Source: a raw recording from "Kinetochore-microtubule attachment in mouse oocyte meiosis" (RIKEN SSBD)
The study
The authors ask how the stability of kinetochore-microtubule attachments is regulated in space and time during meiosis I in mouse oocytes, examining Aurora B/C kinases, the phosphatase PP2A-B56 and stretching of bivalents (paired homologous chromosomes).

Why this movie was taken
It is one of a set comparing oocytes expressing mNeonGreen-Nsl1 (Nsl1 is a kinetochore protein), PP2A-B56ε-mNeonGreen, or PP2A-B56ε-mNeonGreen-Nsl1, a fusion presumably meant to place the phosphatase at kinetochores. Which one this oocyte had is not recorded. Left panel: confocal fluorescence, maximum projection of 17 planes 1.5 µm apart; green is the fusion, magenta is H2B-mCherry (chromosomes). Right panel: transmitted light, middle plane only. Field 30 µm, 0.068 µm per pixel in the original data. 60 frames about 15.1 min apart, 0 to 891.3 min; one is missing and black. The stage at the first frame and any treatment are not recorded. Projection hides depth; whole-field jumps are probably microscope re-centring. Images are smoothed, gamma 0.8, with fixed contrast per channel; a weak channel may show mostly background. Bleaching is uncorrected.

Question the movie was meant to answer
Where and when is the green fusion detectable, and how do the chromosomes behave over time in an oocyte expressing it?

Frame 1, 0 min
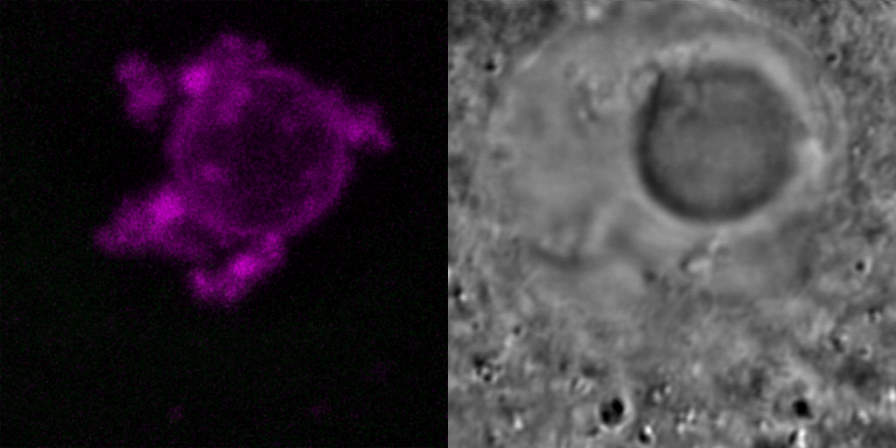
This mouse oocyte is in prophase I, with its germinal vesicle (the large oocyte nucleus) intact: transmitted light shows smooth nucleoplasm, bounded by the granular cytoplasm, around a dense nucleolus about 11 µm across. A single frame cannot tell whether it is still arrested or has already been released. H2B-mCherry shows chromatin wrapping the nucleolus as a thin shell, with brighter clumps on and around it, the "surrounded nucleolus" arrangement that in other work marks fully grown, largely transcriptionally silent oocytes competent to resume meiosis. The brightest knots are probably pericentromeric heterochromatin, and individual bivalents cannot yet be told apart.

When meiosis resumes, Cdk1 activation normally breaks down the nuclear envelope, the bivalents condense, and a spindle without centrosomes assembles around them. Kinetochores, whose microtubule-binding layer includes Nsl1 in the Mis12 complex, then attach to microtubules. Aurora B/C phosphorylation destabilises these attachments; PP2A-B56 opposes it, and bivalent stretching is thought to help stabilise correct ones. Fusing the phosphatase to Nsl1 would test whether kinetochore dephosphorylation alone alters attachment and chromosome behaviour, though this oocyte's construct is unknown.

The channel of the mNeonGreen fusion gives only a very weak cytoplasmic signal, with almost none in the nucleus and no kinetochore foci. The fusion may be scarcely translated yet and kept out of the nucleus, or the cytoplasm may simply autofluoresce.

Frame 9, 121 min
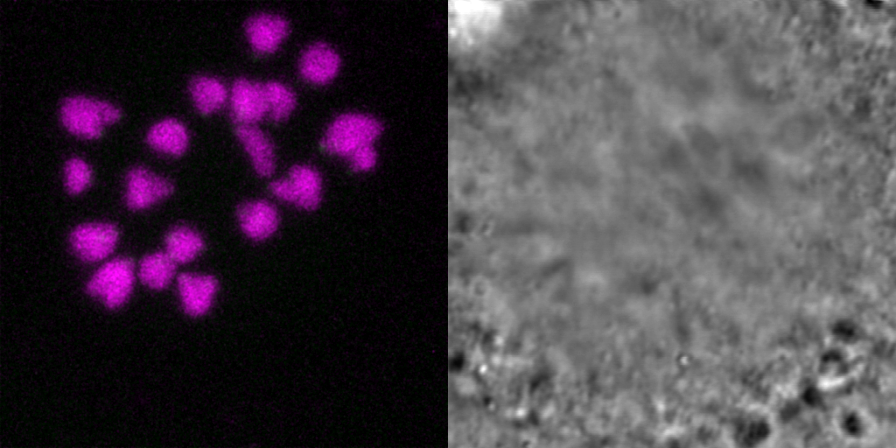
The oocyte has resumed meiosis and entered prometaphase I, and its kinetochores have begun to recruit the fusion. Germinal vesicle breakdown took no more than 15 min: the nuclear boundary and nucleolus vanished, and chromatin collapsed into one brighter, compact mass about 12 µm across, as expected when Cdk1 activity rises. A diffuse haze of fusion then surrounded the chromatin, probably protein entering the former nuclear area, and thinned by 30 min.

The bivalents then condensed and separated, mostly by 76 min. About 17 to 20 bodies can be counted of the expected 20. They have spread over roughly 23 µm, leaving gaps in the middle, and the outward movement has slowed. In other work, bivalents move outward on a growing ball of microtubules; that probably happens here too, in the granule-poor zone, though microtubules are unlabelled. Most bivalents are compact and not aligned; one is elongated, perhaps early stretching or merely its orientation.

The first few foci appeared at 45 min, about 19 stood out by 76 min and about 22 to 30 do now, faint but sharp, at chromosome edges and often two or more to a body. Mouse centromeres lie near chromosome ends, so these are most simply kinetochores.

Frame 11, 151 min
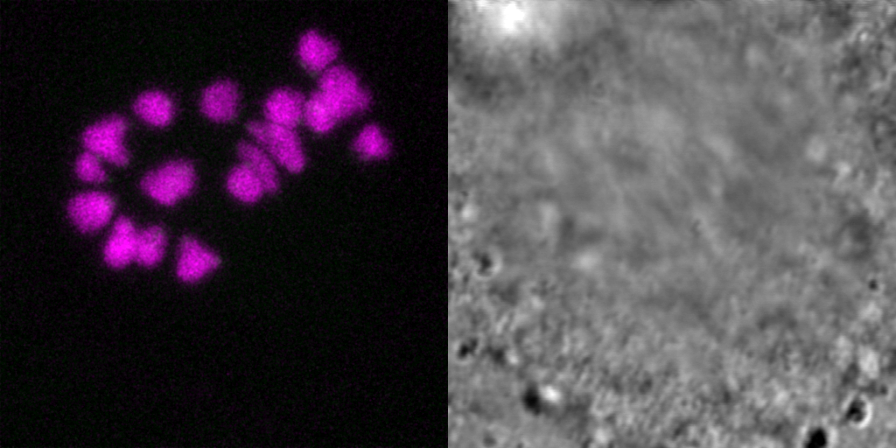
The bivalents are beginning to organise along a common axis, probably as the microtubule ball becomes bipolar. Their cloud has narrowed from about 17 to 13 µm in one direction while staying roughly 22 to 23 µm long in the other, giving a curved band around a gap largely free of chromosomes. This resembles the prometaphase belt, in which bivalents gather along the spindle surface at the rim of the future equator (PMC12457643), although projection or spindle rotation could contribute to the narrowing.

The elongated bivalent seen earlier has kept its orientation, and a neighbour now lies extended almost parallel to it, both across the band. That makes random tumbling less likely and suggests pulling along a shared spindle axis; faint streaks in the granule-poor zone run roughly the same way. Most bivalents remain compact and off any single plate, so stable bi-orientation cannot be inferred for them.

The fusion marks about 30 faint foci at chromosome edges, somewhat brighter than at 121 min, so recruitment to kinetochores continues as the belt forms. They do not yet lie in clear opposite pairs.

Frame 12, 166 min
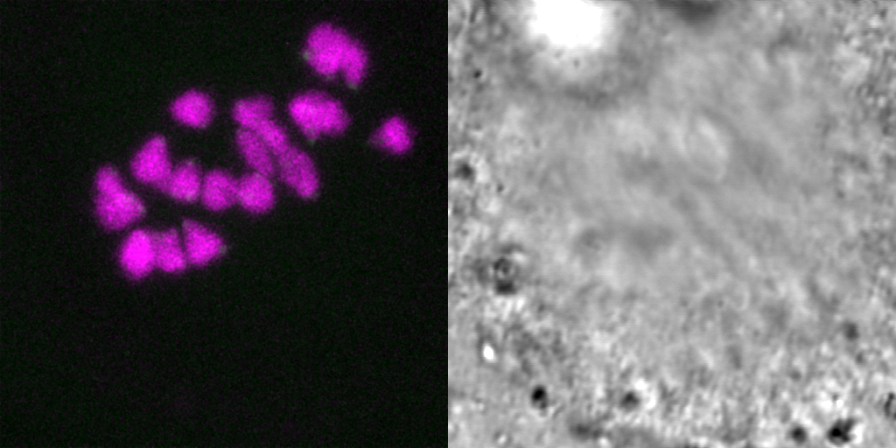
The bivalents are drawing together within the forming spindle. The curved belt has closed in: four bodies now sit side by side across its former gap, although the whole group still spans about 22 µm and several bivalents remain outlying. This is early, incomplete congression, with no metaphase plate yet.

The elongated bivalents have kept their tilt across the band, and what may be two now lie nearly end to end. Clearer streaks in the granule-poor zone run the same way, strengthening the case for one spindle axis.

The fusion now forms about 35 foci at chromosome edges, notably at pointed corners, approaching the 40 homologous kinetochores expected from 20 bivalents. The tapering suggests microtubules pulling on them. Several bivalents carry two or more foci, but in this crowded projection few form clear opposite pairs, so bi-orientation remains unproven. The foci have brightened through further recruitment, continuing translation, or both. The whole-field background also jumped, but so did the transmitted light, so that part is probably stray light and not new fusion.

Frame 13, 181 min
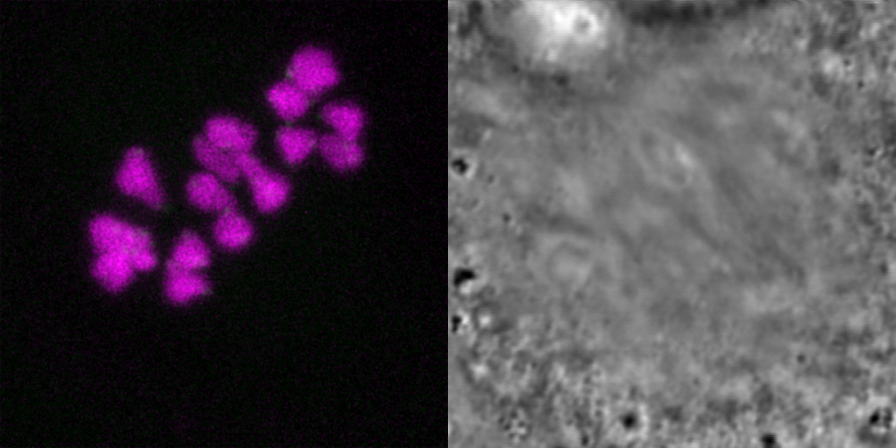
The bivalents are still congressing, and their band now lies more nearly across the presumed spindle axis. Along that axis, marked by streaks in the granule-poor zone, the group has tightened only slightly, staying about 11 µm deep, although the far outlier has been drawn in or regrouped. The band remains about 22 µm long, so this is not yet a tight metaphase plate. The row of four bodies has broken up, showing that it was a passing arrangement. At this interval many individual bivalents cannot be followed with confidence.

One bivalent now tapers to a point along the spindle axis, with a focus of the fusion just beyond its tip. That fits a kinetochore leading the chromatin under microtubule pull. A central bivalent has a drawn-out neck, suggesting stretch, although overlap could mimic it. Other bivalents remain compact, so tension is probably uneven.

About 40 foci of the fusion can now be resolved, close to two for each of 20 bivalents, so nearly every homologous kinetochore is probably marked. They are no brighter than at 166 min.

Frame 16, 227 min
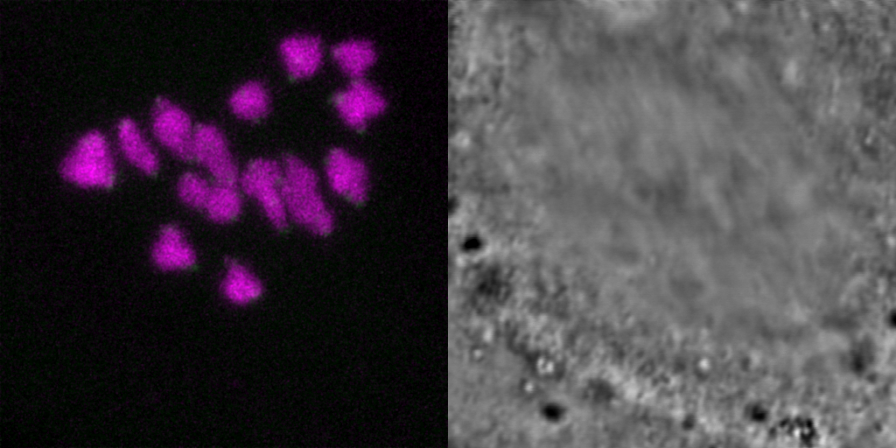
The bivalents are now being stretched along a common spindle axis, yet congression has not advanced. Clumped bodies loosened by 196 min, and from 211 min several central bivalents lay side by side as parallel, tapered bodies about 4 to 6 µm long, matching the finer streaks in the granule-poor zone. Such shared alignment is hard to get from random overlap, so several have probably bi-oriented, their homologous kinetochores pulled toward opposite poles while chiasmata hold them together.

Others stay compact and off the plate: two on one side of the central row, and several on the other and toward one end. Along the axis the group has widened from about 11 to 15 µm, so the gathering seen earlier has partly been undone. Rotation or a growing spindle may contribute, but unstable or one-sided attachments could also keep these bivalents out.

The fusion forms about 42 to 44 foci, and many bivalents carry one at each end, including the tapered tips. This is the two-kinetochore pattern expected of homologues facing opposite poles. Compact bivalents carry foci too, so they have kinetochores but lack visible tension. The pattern does not reveal which construct is present.

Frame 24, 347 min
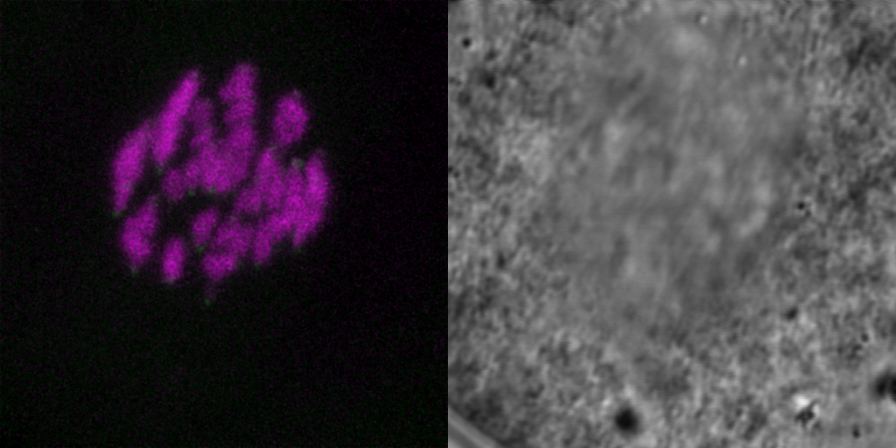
The bivalents have probably completed much of their congression, and stretching is now widespread rather than confined to the central few. Until about 302 min the two populations persisted: central bivalents drawn out to about 6 to 8 µm along the axis, and compact ones left outlying on both sides, probably awaiting stable bi-orientation. In other mouse oocytes, too, inner bivalents stretch before outer ones (PMC12457643). By 332 min the chromosomes had gathered from about 22 to 18 µm across, as compact, evenly spaced bodies.

That compactness need not mean lost tension. The granule-poor zone became rounder and lost its streaks, so the spindle had probably turned nearly end-on, foreshortening stretched bivalents. Now most bivalents appear as slender, parallel bodies up to about 7 µm long, tilted along a new direction within 14 to 16 µm, fitting an oblique view of a plate under tension. Homologues have not parted: no two separating sets are visible.

The fusion marked about 35 to 46 foci through this interval, two at opposite ends of many bivalents, and at 347 min it sits at the tapered tips. Kinetochores on both ends of one stretched body are what bi-oriented bivalents should show.

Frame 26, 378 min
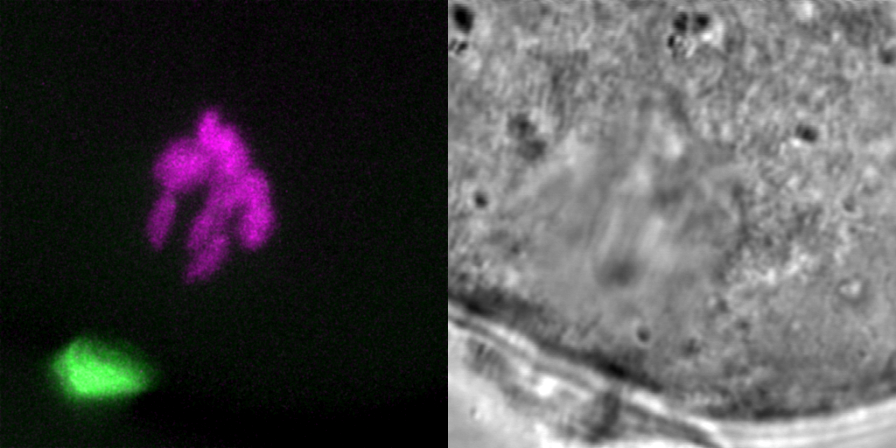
The oocyte has gone through anaphase I: the homologues separated between 347 and 363 min, about 5.5 h or slightly more after germinal vesicle breakdown. In one step the H2B signal of the set inside the oocyte fell to about half of its 332 min level and stayed near that. Where resolved, its bodies now carry a fusion focus at one end, all on the side away from the cortex, with arms trailing toward it. A stretched bivalent would carry two; single leading kinetochores are what a segregating half-set should show.

At 363 min a band of intense fusion signal about 15 µm long and 1 to 2 µm thick lies along the oocyte margin, between this set and a small H2B-positive body just outside, which lacks the fusion and is probably polar body chromatin. By 378 min the band has gathered into a mass about 6 by 4 µm. That fits the central spindle narrowing into a midbody as the polar body is pinched off. In somatic cells PP2A-B56 acts with KIF4A at the anaphase central spindle (PMC7108865), so the signal hints at a PP2A-containing fusion without proving it.

The kept chromosomes have drawn together to about 12 by 9 µm, and their kinetochore foci are weaker.

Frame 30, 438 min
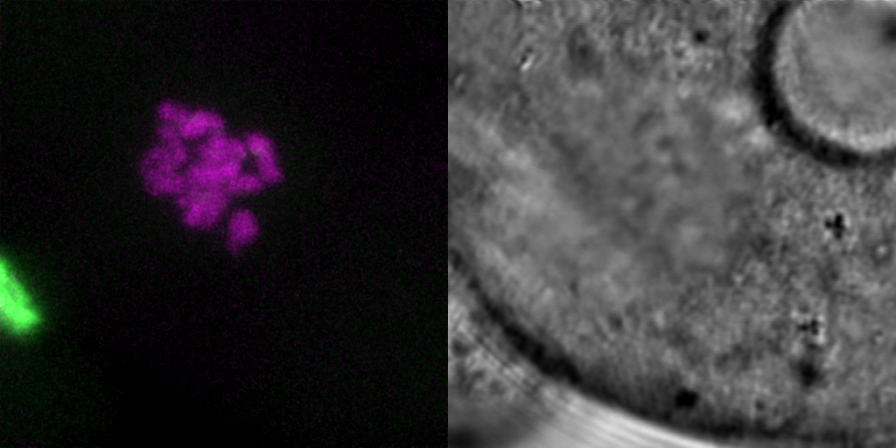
The kept chromosomes have passed through telophase I into the brief interval before meiosis II. By 393 min they had merged into one compact mass about 7 by 9 µm, as a segregated set does, with bodies indistinguishable. The H2B signal has stayed near half of the pre-anaphase level throughout, as expected if half the homologues went to the polar body. They loosened from 423 min and now form short bodies within about 8 by 11 µm, one set apart. In other mouse oocytes this clumped, partly decondensed interkinesis also lasts about 40 min (PMC6680117).

The intense fusion mass, about 4 to 6 µm across, persisted at the oocyte margin beside a body outside the cortex that is partly in view, most simply the midbody and the first polar body. A separate H2B-positive patch without fusion lay beyond it at 423 min, probably polar body chromatin, although no complete polar body is imaged.

The kinetochore foci are at their weakest since early prometaphase, only about 2 to 5 standing out. That fits outer kinetochore loss or less fusion there as Cdk1 falls, although clumping also hides foci. A smooth round body that entered view inside the oocyte is probably an oil droplet left by microinjection.

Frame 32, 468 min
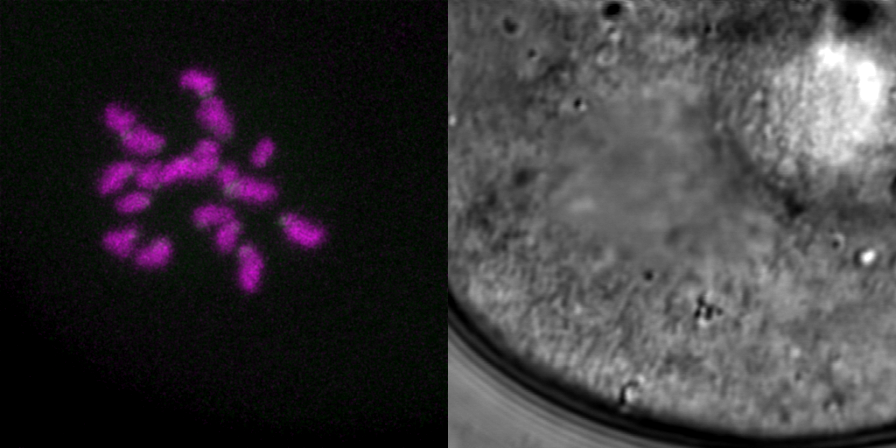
The chromosomes are dispersing as sister pairs (dyads) entering prometaphase II, when a new spindle would still be sorting them. Their cluster opened from about 11 to 16 µm across within the first 15 min, then slowed to about 17 µm. They lie in the granule-poor zone, in many directions with no plate or shared axis.

About 17 to 19 bodies are now resolved, close to the 20 expected of a haploid set of dyads. They are short rods, about 2 to 3 µm long, and together hold only about 60% of the H2B signal seen before anaphase. The fusion gives the clearest evidence: most resolved bodies carry one focus, at one end. Mouse sister chromatids join near their terminal centromeres, so a dyad should look this way, whereas bivalents carried a kinetochore at each end. Where two bodies touch end to end, the focus usually belongs to one of them.

Kinetochore foci have returned quickly, from about 3 at 438 min to 23, which fits kinetochores rebuilding as Cdk1 activity rises again. The intense mass at the oocyte margin left the field as the view shifted, so its fate cannot be followed.

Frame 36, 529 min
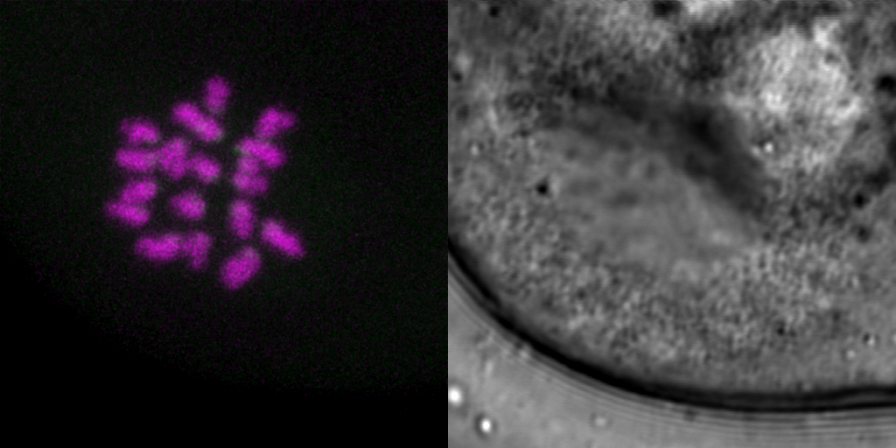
The chromosomes are sorting into an evenly spaced, rounded array, a prometaphase II or early metaphase II plate seen roughly from one pole. The scattered group of 468 min opened its gaps and became a disc about 13 by 15 µm by 499 min, with close to 20 bodies. It then changed slowly. At 514 min many outer bodies pointed outward like spokes, a rosette. By 529 min this had become less regular, so a settled plate is not shown.

The fusion explains the rosette. Each outer dyad carries its focus at the inner end, about 1 µm nearer the array's middle than the dyad's own centre, with arms pointing out. Microtubules probably hold the kinetochores while arms are pushed outward. About 30 foci for some 20 bodies, some visibly double, fits sister kinetochores partly resolving from one another. In other mouse oocytes chromosomes individualise and congress in about 70 min in prometaphase II (PMC6680117), similar to the pace here.

The round body beside the granule-poor zone lies inside the oocyte and contains no H2B, so it is probably an injected oil droplet and not the polar body. The foci are now as bright as at their meiosis I peak or slightly brighter.

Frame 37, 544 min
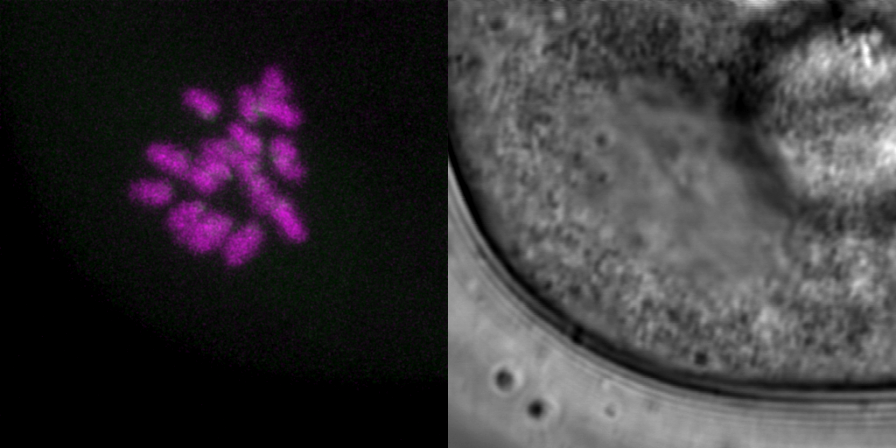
The chromosomes' spindle has probably tilted, carrying the rosette from nearly face-on toward an oblique view. The array has shrunk only slightly, from about 15 to 14 µm at its longest, but its even gaps have closed, and several chromosomes now overlap in clumps and in a slanting row along one side. About 15 or 16 bodies can be separated, so the lower count reflects overlap rather than loss.

Many chromosomes now tilt in a similar direction, and fine streaks running the same way have returned to the granule-poor zone. This suggests microtubules still hold them on a shared spindle axis. They remain about 2.5 to 3.5 µm long, the size of dyads and much shorter than the stretched bivalents of 347 min. Some bodies still sit apart, so alignment in meiosis II looks incomplete.

The fusion still forms about 27 foci, one on most separate dyads and generally on the side facing the group. Kinetochores therefore lie inward and arms outward, as in the rosette, despite the changed view. The round body beside the spindle still lacks H2B.

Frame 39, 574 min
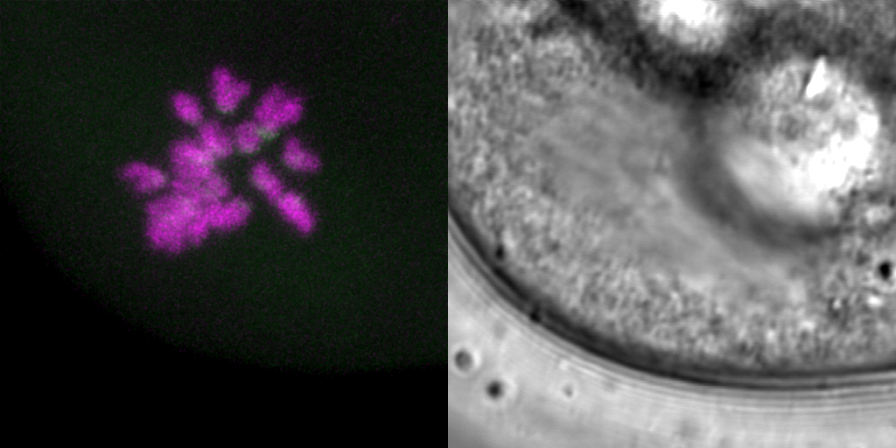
The dyads are rearranging without settling into a plate. At 559 min those on one side lay as a loosely parallel row, all tilted alike, as if sharing a spindle axis. By 574 min several had merged into a dense clump at one end, while about six bodies stayed apart on the other sides of a central gap. The array still spans about 14 µm, so the clump is probably overlap from renewed spindle tilt or uneven regrouping, not congression. Streaks in the granule-poor zone have faded, which also fits a changed view.

One two-lobed body, about 5 to 6 µm long, has kept its orientation since 544 min. Its fusion signal lies toward the group and near the join, not at both tips as in a stretched bivalent, so it is probably two dyads in contact.

The fusion forms more than 30 foci, one on each separate dyad, again mostly facing the group's middle; the brightest lies between neighbours near one end and probably combines several kinetochores. These foci have brightened since 544 min relative to their surroundings. The higher cytoplasmic signal at 574 min comes with brighter transmitted light and is probably stray light, so it is weak evidence for translation.

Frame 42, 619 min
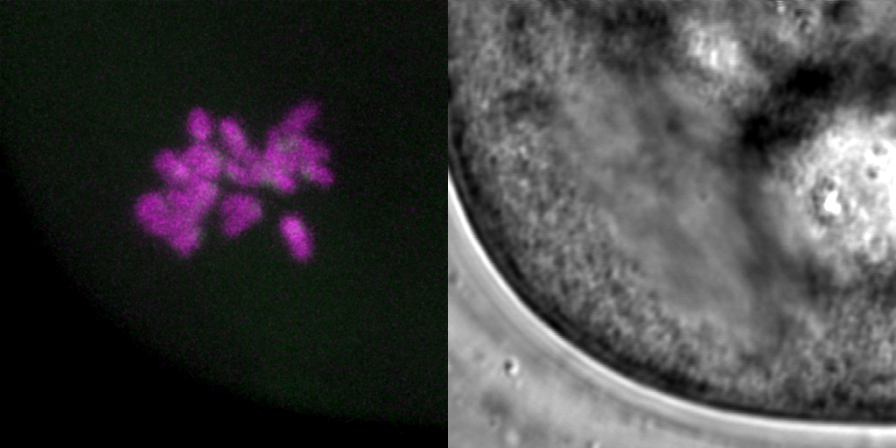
The dyads are regrouping across the spindle and still have not formed a tight plate. By 589 min they had sorted loosely into two clusters. By 619 min these are joined in a slanting band about 15 µm long, lying roughly across the elongated granule-poor zone that probably holds the spindle. Renewed congression would produce this, but a spindle turning toward edge-on view would too. One chromosome stays off the band toward one spindle end, its long axis roughly along the spindle. Its fusion focus is at the end facing the band, so its kinetochores lead inward, but its attachment is probably not yet balanced.

The two-lobed body came apart by 589 min, leaving one half isolated with a single terminal focus, as expected of two dyads that had only touched.

The fusion now forms about 28 to 36 foci, concentrated along the middle of the clusters and band. At 589 min arms radiated from them, so kinetochores face inward as in the earlier rosette. The round body beside the spindle still lacks H2B.

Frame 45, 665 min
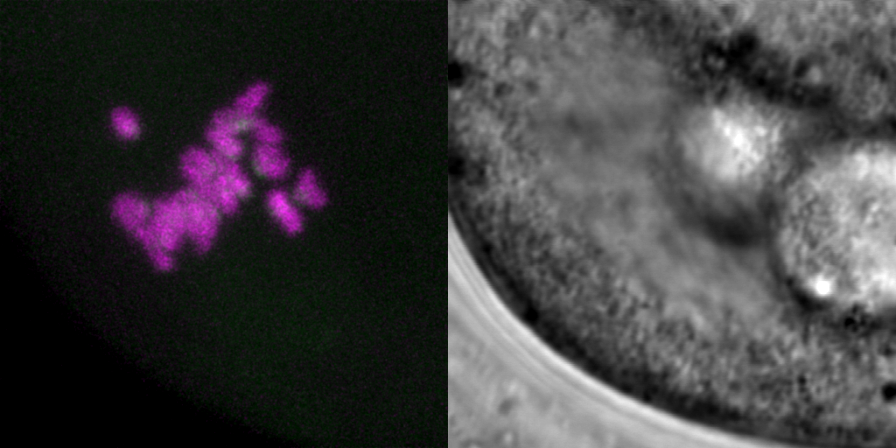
The dyads came close to forming a metaphase II plate and then partly lost it, which suggests that some kinetochore attachments are still unbalanced. By 634 min most lay in a straight band about 14 µm long and 4 µm deep across the granule-poor spindle zone, so the regrouping of 619 min was probably real congression, not just tilt. By 650 min the stragglers on one side had reached the band.

Within the next 15 min one chromosome appeared about 6 µm off the opposite face, toward the other spindle end, and several separated again on the first side. Dominant pull toward one pole would explain the lone chromosome, perhaps after a lost attachment. The band also turned steeply, so rotation may have exposed one previously hidden. This is not anaphase II: most chromosomes remain in one group, and their total H2B signal has not dropped.

The fusion runs along the middle of the band as a line of partly merged foci, with arms projecting on both faces, as expected when sister kinetochores sit at the spindle equator. The lone chromosome carries its own focus, so it still has marked kinetochores.

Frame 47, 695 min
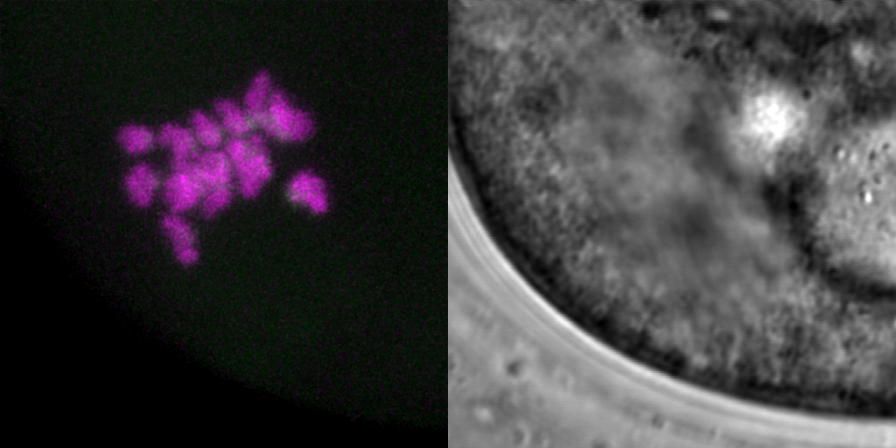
The dyads are still failing to hold a plate: the single band opened into two loose rows, with some chromosomes outside both. The lone chromosome came closer to the group by 680 min, the gap shrinking from about 6 to 4 µm, and now sits at the end of one row. It was probably recaptured or pulled back by microtubules, although continued turning of the array, whose band became less steep, could also have closed the gap.

The rows lie only about 3 µm apart, with another chromosome now projecting beyond one of them. A plate tilting toward face-on could produce this, as could unequal pull on individual chromosomes. Early anaphase II is poorly supported: fusion foci lie within both rows and are not spread farther apart than the chromatin, whereas kinetochores should lead separating sets outward.

One outlying chromosome carries a focus on its group-facing side, consistent with kinetochores being drawn inward. The fusion marks about 30 to 40 foci, and kinetochore marking has therefore not been lost as the plate loosened.

